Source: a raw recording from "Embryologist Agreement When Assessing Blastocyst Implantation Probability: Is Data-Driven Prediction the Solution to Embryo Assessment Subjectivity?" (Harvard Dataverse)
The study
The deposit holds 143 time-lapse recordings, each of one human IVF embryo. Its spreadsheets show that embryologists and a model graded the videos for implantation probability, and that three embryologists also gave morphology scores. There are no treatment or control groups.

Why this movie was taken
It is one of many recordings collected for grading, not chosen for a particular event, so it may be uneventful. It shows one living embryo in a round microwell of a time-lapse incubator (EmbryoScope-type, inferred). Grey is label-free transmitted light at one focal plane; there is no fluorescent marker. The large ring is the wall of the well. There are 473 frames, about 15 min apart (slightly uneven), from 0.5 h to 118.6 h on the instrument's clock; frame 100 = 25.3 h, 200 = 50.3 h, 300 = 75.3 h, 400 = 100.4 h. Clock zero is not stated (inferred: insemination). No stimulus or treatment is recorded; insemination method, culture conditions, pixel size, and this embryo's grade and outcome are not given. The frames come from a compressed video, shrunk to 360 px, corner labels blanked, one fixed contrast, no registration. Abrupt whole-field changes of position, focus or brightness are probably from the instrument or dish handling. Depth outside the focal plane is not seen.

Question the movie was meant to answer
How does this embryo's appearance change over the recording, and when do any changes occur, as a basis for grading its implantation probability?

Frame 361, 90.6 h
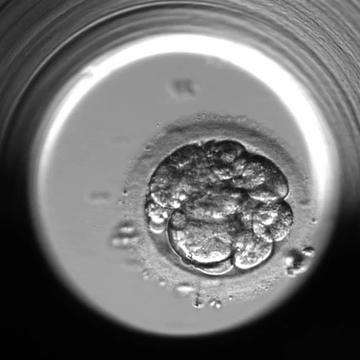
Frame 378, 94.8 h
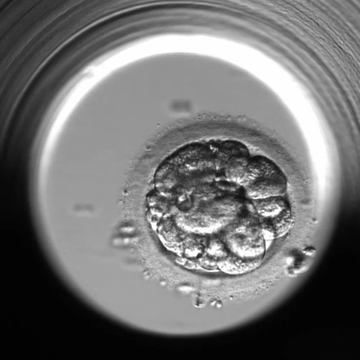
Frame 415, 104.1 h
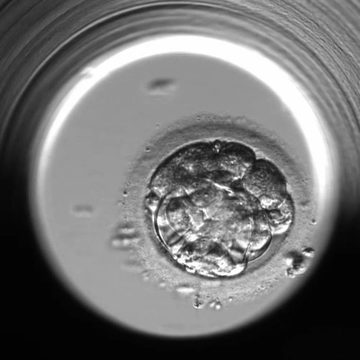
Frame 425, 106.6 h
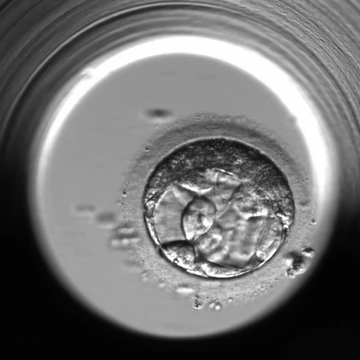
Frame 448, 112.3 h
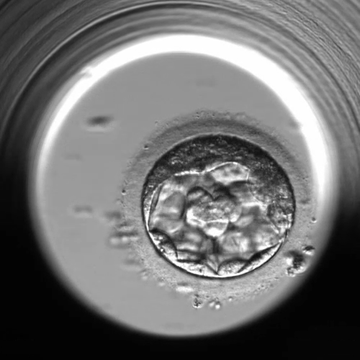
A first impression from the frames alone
The cavity seems to form inside a smooth subset of cells before the whole embryo has compacted. Seen: at 98.3 h a smooth curved edge encloses the basal domain while rounded cells and small bodies lie outside it. At 104.1 to 105.1 h thin rims curve around the clearing interior on both sides, yet the flank cells are still rounded behind notches. Established: a cavity needs tight junctions around it. Inference: a local group may have sealed its own epithelium and started pumping, with other cells recruited afterwards, so complete compaction would not be required. The notes describe cavitation but not this nested order.

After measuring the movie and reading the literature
Embryo cavity opens before side cells flatten
In this one human embryo the fluid cavity became visible inside a smooth group of cells while at least two round cells still bulged beside it, and those cells lay flat only as the embryo swelled against its shell, which fits the known pattern of incomplete compaction.

What cannot be tested comes first: with one focal plane and no marker, no result here shows where the epithelium was sealed or which cells pumped fluid.

The order the first reader described is visible in this one embryo. At about 98 h a smooth curved edge bounds the lower and left part, with at least two round cells bulging on the right flank. Thin rims appear at 103 h and clear compartments split by septa at 104-105 h. One flank notch, tracked frame by frame, was 8-9.5 px deep until 103.6 h, still 7.5 px at 104.1 h, and under 2 px only by 106.4 h. The cavity is therefore seen before the flank is smooth. The measured clearing, a fall in fine texture, begins at about the same time as the notch starts to shallow (frames 414-418), so the two processes start together and the earlier lead rests on rims judged by eye. Drift is half a pixel or less. Movie compression cannot make a 9-px notch, but viewing a single plane can hide overlap of cells at other depths.

How the flank became smooth is less certain. When the embryo's edge drew back at frames 437 and 443, the same notch reopened at the same angle, to 3.5 and 4.5 px, and closed again on re-expansion. That fits cells pressed flat by swelling. It was only half the former depth, however, and cells faced the cavity at that flank at frames 427-434, so some may have joined the wall, or may always have been part of it with domed outer faces.

In two of three other embryos cavity compartments open while the outline is still lobed, judged by eye. The complete nested order is not clearly repeated in any of the three.

Partial compaction before blastulation is well described. In the nearest paper, 83 of 281 morulae left cells out, and blastulation in that group began at 102.3 h on average (PMC9883889). In another, 319 of 835 biopsied blastocysts came from partially compacted morulae (PMC10772106), so it was already known that complete compaction is not required. Left-out cells have been followed to the blastocyst's surface (PMC5575028). The source paper could not be opened; the record mentions only grading.

What is left is a timed example in one embryo. Focal stacks through a contraction, or junction staining, would tell pressed cells from joined ones.

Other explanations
(a) Late recruitment: flank cells join the epithelium after the cavity opens. About 30% for at least some cells; compatible with the best explanation. For: cavity-facing cells at the flank at f427-434 and incomplete reopening. Against: the seam persists at the same angle; an inner line separates the flank from the cavity at f418-424 and f437.
(b) The whole embryo was already one sealed epithelium and the flank cells were only domed at their outer faces. About 30%. For: one plane cannot see basal junctions; two other embryos open a cavity while lobed. Against: a rim lies between the domain and the flank cells.
(c) The rim is one large vacuolated cell. About 5%. Against: several cell bodies and septa in the domain at f399-419, and the space becomes the blastocoel by f427-430.
(d) Drift, focus or compression artefact. Below 3% for the notches and the clearing. Overlap of cells at different depths in a single plane is a real limit and is counted under (b), not here.
(a) and (b) are not exclusive of the best explanation for every cell, so the figures do not sum to 100.

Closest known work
Nearest: PMC9883889 (opened). EmbryoScope embryos; partial compaction with cell exclusion in 83 of 281 morulae, partial of any kind in 153 of 281, decompaction and re-compaction in 59.8%. Mean start of blastulation with exclusion 102.3 h, against a visible lumen at about 103-104 h here. Same: a compacted part goes on to blastulate while other cells stay out. Differs: in the passages read it does not time the lumen against individual notches.
PMC10772106 (opened): 319 of 835 biopsied blastocysts (38%) came from partially compacted morulae, so complete compaction is not required.
PMC5575028 (opened): cells left out at compaction stayed on the outer surface of the blastocyst.
PMC13124717 (opened): outcomes of transferred blastocysts from partially compacted morulae.
PMC13287814 (opened): microlumens between cells merging into the blastocoel in blastoids, citing mouse work; separate compartments at f415-419 resemble this, but only by appearance.
Left as new: only the 15-min timing of one notch against the lumen, and its reopening, in one embryo.

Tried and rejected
Two automatic whole-outline traces locked on the zona in places and failed on CDYK, which is plainly lobed; their concavity and area values are not used. Fixed-angle kymographs (read to about 2 px) and a dark-rim trace of one notch (overlay checked) replaced them. Texture as a measure of collapse was dropped: it rises at f439-445 but also at f463-469 (14.6), so it is not specific. An earlier version of this report called the lumen's lead a clean 1.5-3 h; measurement shows a common start, so that was narrowed. Nesting more than 12 h before the lumen was narrowed because divisions intervene.

